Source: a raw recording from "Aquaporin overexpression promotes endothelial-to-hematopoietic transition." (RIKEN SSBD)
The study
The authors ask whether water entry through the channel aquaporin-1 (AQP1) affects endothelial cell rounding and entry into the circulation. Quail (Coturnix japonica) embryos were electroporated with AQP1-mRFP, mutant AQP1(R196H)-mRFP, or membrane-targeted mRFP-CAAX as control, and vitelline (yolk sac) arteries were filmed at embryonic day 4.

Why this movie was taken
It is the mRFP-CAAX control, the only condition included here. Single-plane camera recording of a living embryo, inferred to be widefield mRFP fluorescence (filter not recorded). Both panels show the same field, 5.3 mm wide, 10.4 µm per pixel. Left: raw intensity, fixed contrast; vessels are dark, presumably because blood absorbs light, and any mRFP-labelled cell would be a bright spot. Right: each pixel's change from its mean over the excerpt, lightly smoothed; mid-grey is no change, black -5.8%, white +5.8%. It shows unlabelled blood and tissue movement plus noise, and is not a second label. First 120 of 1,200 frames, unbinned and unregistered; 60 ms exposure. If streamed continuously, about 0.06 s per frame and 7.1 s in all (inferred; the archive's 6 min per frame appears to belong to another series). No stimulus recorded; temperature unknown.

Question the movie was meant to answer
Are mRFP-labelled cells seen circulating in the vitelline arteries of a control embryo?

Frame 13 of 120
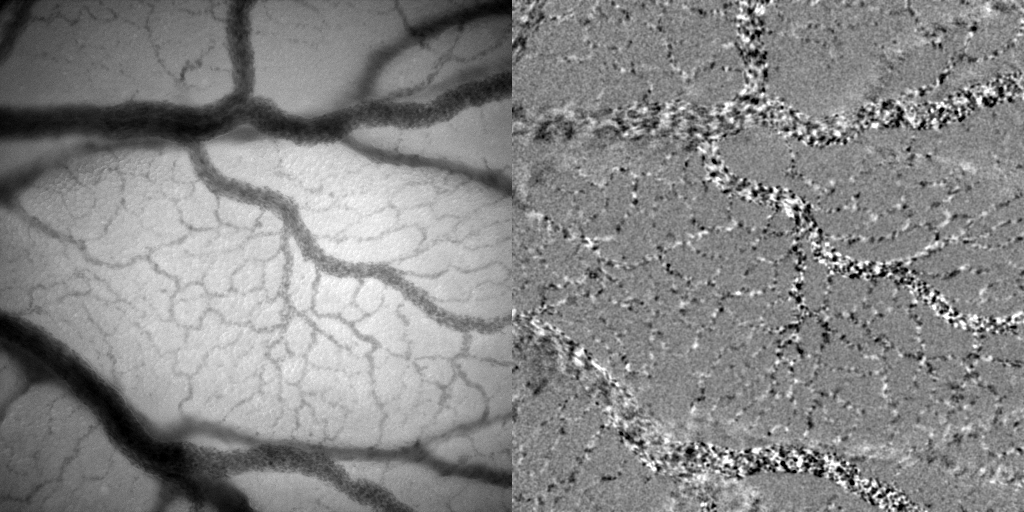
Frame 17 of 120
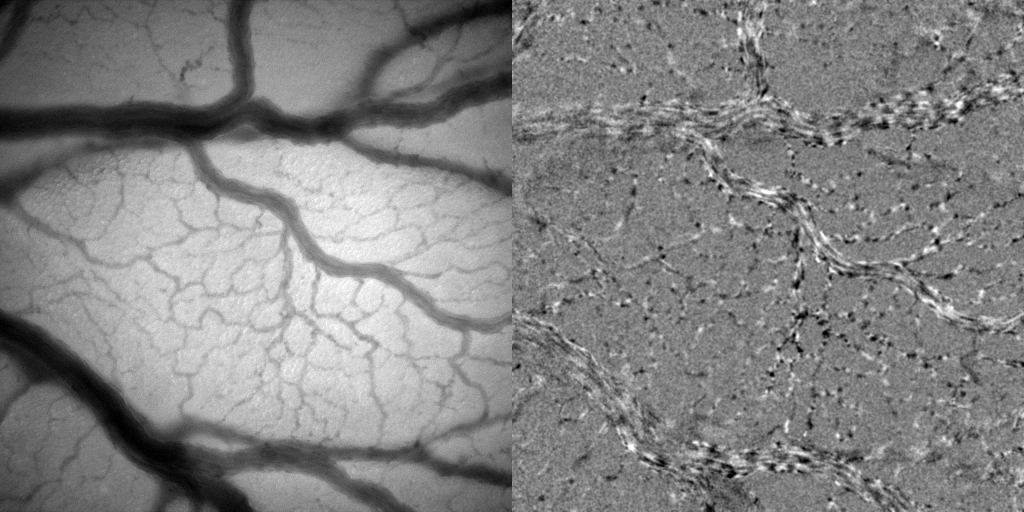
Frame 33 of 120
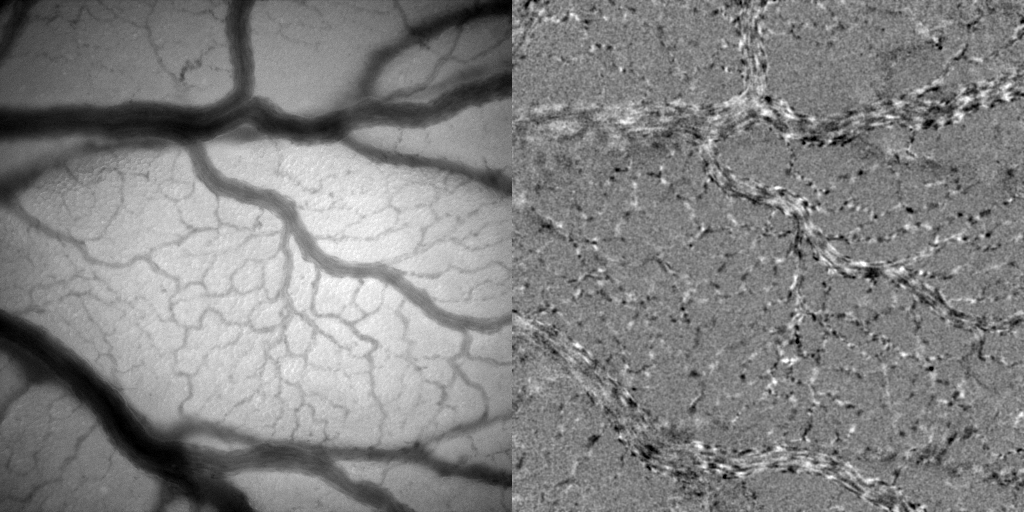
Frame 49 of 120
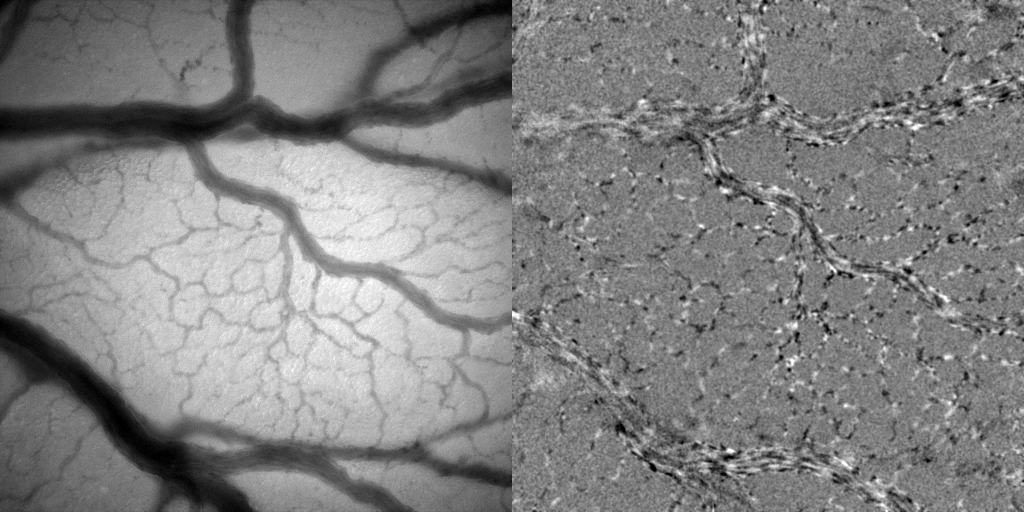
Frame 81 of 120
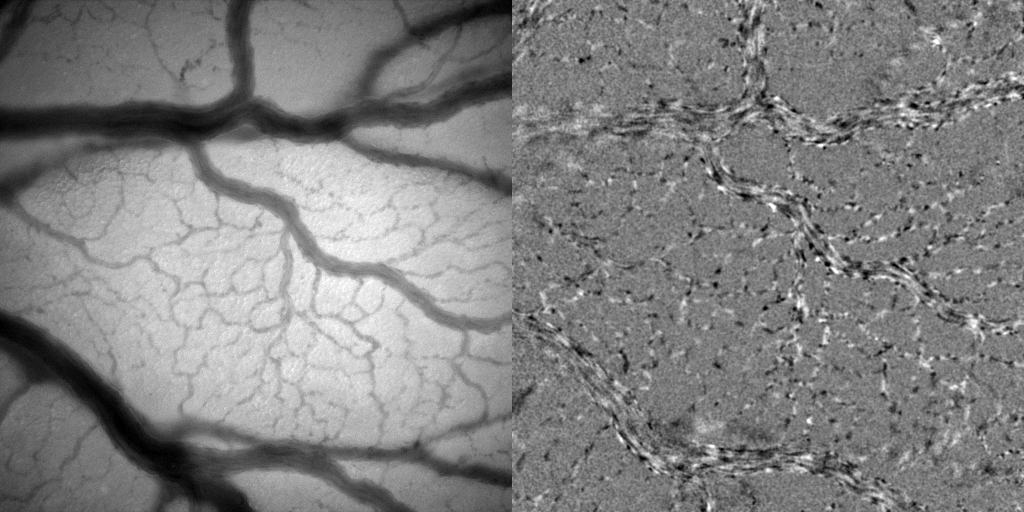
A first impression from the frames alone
Peripheral yolk-sac veins stop and slip backward once per beat, with the slip fading upstream. Seen: venous streaks turn into sharp grains for about three frames at all seven pauses. As measured in the notes, red-cell groups step back about 60 µm near the upper trunk's exit, 30 to 40 µm in the lower trunk, 20 to 30 µm in the side vessel and about zero in the outer branches. Inference: atrial or sinus venosus contraction sends a pressure pulse back up a vein without effective valves, and the compliant branches absorb it. This matters for detached endothelial cells because venous wall shear would change sign once per beat. A spillover of arterial pulsation through the mesh is less likely, because it should be strongest upstream.

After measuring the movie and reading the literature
Yolk-sac veins briefly flow backward every heartbeat
In one living quail embryo, blood in the large yolk-sac veins slipped backward by up to about 60 micrometres at each of seven heartbeats, just before a neighbouring artery pulsed, and the slip faded to zero in branches further upstream.

The decisive test of the first reader's cause, filming the heart with the veins, cannot be run here. What follows is one embryo, one movie and seven beats.

The sharply focused vessels are veins: unlabelled red cells converge from small branches into two trunks leaving on the left, although the record calls the vessels arteries. Once per 16.3 frames the streaks sharpen into grains, and blood does more than stop. It slips backward in 7 of 7 beats in the upper trunk, the near and middle side vessel and the near right branch, and in 0 of 7 at the far ends of both. Mean slip is about 65 µm in the upper trunk and falls smoothly to zero along each branch.

The raw data processing is an unlikely source. The frames are single-plane, unbinned and consecutive, so no projection or time averaging is involved. Slip was measured from the raw panel, and subtracting each pixel's mean cannot create opposite motion confined to seven pauses. Synthetic shifts are recovered, vessel halves agree, and tissue moves under 0.1 px with the beat. The excerpt is the first tenth of the recording, so only persistence is untested.

Three observations place the drive on the heart side. Reversal is strongest downstream. The pause arrives later upstream in 7 of 7 beats, by 0.40-0.47 frame from trunk to far side vessel. And it precedes the upstroke of one identifiable artery in 7 of 7 beats, by about 1.6 frames, or 96 ms if streamed at 60 ms; the sign holds at every threshold tried. Arterial spillover or squeezing predicts the opposite order. Timing just before ejection suits atrial contraction, but ventricular regurgitation and passive recoil remain possible.

Storage in a compliant tree is partly seen. The upper trunk widens by about 1.2% in 7 of 7 beats, beyond a mid-cycle control; elsewhere the change cannot be separated from control scatter. The slip gradient would need about 1.6-1.9% more lumen.

Against a simple travelling wave, recovery lags more than the fall, and one falling-edge comparison is later in only 4 or 6 of 7 beats. The lower trunk gives no clear lag. I therefore claim a lag, not a wave speed.

Venous pulsation from retrograde cardiac waves is known in embryonic umbilical veins, and the a-wave in the ductus venosus. What remains new is the visible limit of reversal within yolk-sac veins. The source paper was not found. The slow beat, about 61 per minute, suggests cooling or a wrong frame interval, so the size may not be typical. Changing wall shear and effects on detached cells were not measured.

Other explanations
1. Arterial pulsation through the capillary mesh. Predicts upstream first and after the arterial pulse. Came out against: upstream later in 7 of 7, before the arterial upstroke in 7 of 7, no slip upstream. Amplitude growing toward the heart does not by itself exclude it, since a human umbilical-cord model gives that with arterial drive (PMC13607996). About 0.03.
2. Arteries squeezing adjacent veins. Venous reversal comes during the arterial diastolic minimum. About 0.02.
3. Ventricular regurgitation through an immature atrioventricular canal. Should coincide with ejection; reversal leads one artery by about 0.1 s, but transit times from the heart along arteries and veins are unknown. About 0.12.
4. Loss of forward drive followed by elastic recoil of the tree, without an active contraction. Would also give a stop and some slip from the heart end; trunk widening during the slip favours active reflux but does not settle it. About 0.08.
5. Tissue shift, focus change, motion blur, aliasing or display. Tested and rejected. About 0.01.
6. A cooled or unwell embryo exaggerating a small reversal. Untested; concerns how typical the size is.

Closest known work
All were opened as passages around search words, not read in full.
Nearest: PMC11137303 (opened), a review of mouse and human extraembryonic circulation: pulsation in embryonic umbilical veins likely originates from retrograde waves caused by heart contractions (citing Mu and Adamson 2006). Same mechanism. Left as new: an avian yolk-sac venous tree, slip measured from the blood itself at several sites, and the place where reversal ends.
PMC5863249 (opened): ductus venosus a-wave comes from atrial contraction and can be absent or reversed. Same phase; human, central vein, Doppler.
PMC4227466 (opened): a-wave reversal and umbilical venous pulsation used as signs of abnormal flow in mouse embryos.
PMC13607996 (opened): umbilical vein oscillation growing toward the fetus, explained by arterial and placental coupling. Similar gradient, different cause.
PMC8440514 (opened): chick vessels by laser speckle, heartbeat-locked fluctuation in a main vein at day 10, no direction.
PMC4019654 (opened): chick vitelline velocity maps at HH13-17; no venous reversal in passages read.
PMC4117980 and PMC8065436 (opened): vitelline vein ligation; not reported in passages read.
PMC3667859 (opened): early quail circulating endothelial cells; not reported in passages read.

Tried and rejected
Tissue shift, repeated frames, saturation and tracking bias: rejected as causes. Wave speed from the lower trunk: interval spans zero. A clean travelling wave: not established, because falling and recovery edges lag unequally. Widening outside the upper trunk: not separable from control. A fixed-brightness width measure gave larger widening everywhere but is confounded by brightness change in the lumen, so is not used. Peak forward speeds: unreliable where streaks blur. Direction in four of five out-of-focus vessels: inconsistent or low correlation, so arterial timing rests on one vessel. Brightness of deep vessels: shares phase with background, not used. The automatic beat-111 timing in a check picked the wrong crossing; corrected in a check and remeasured in a check. A check failed and was rerun in a check.

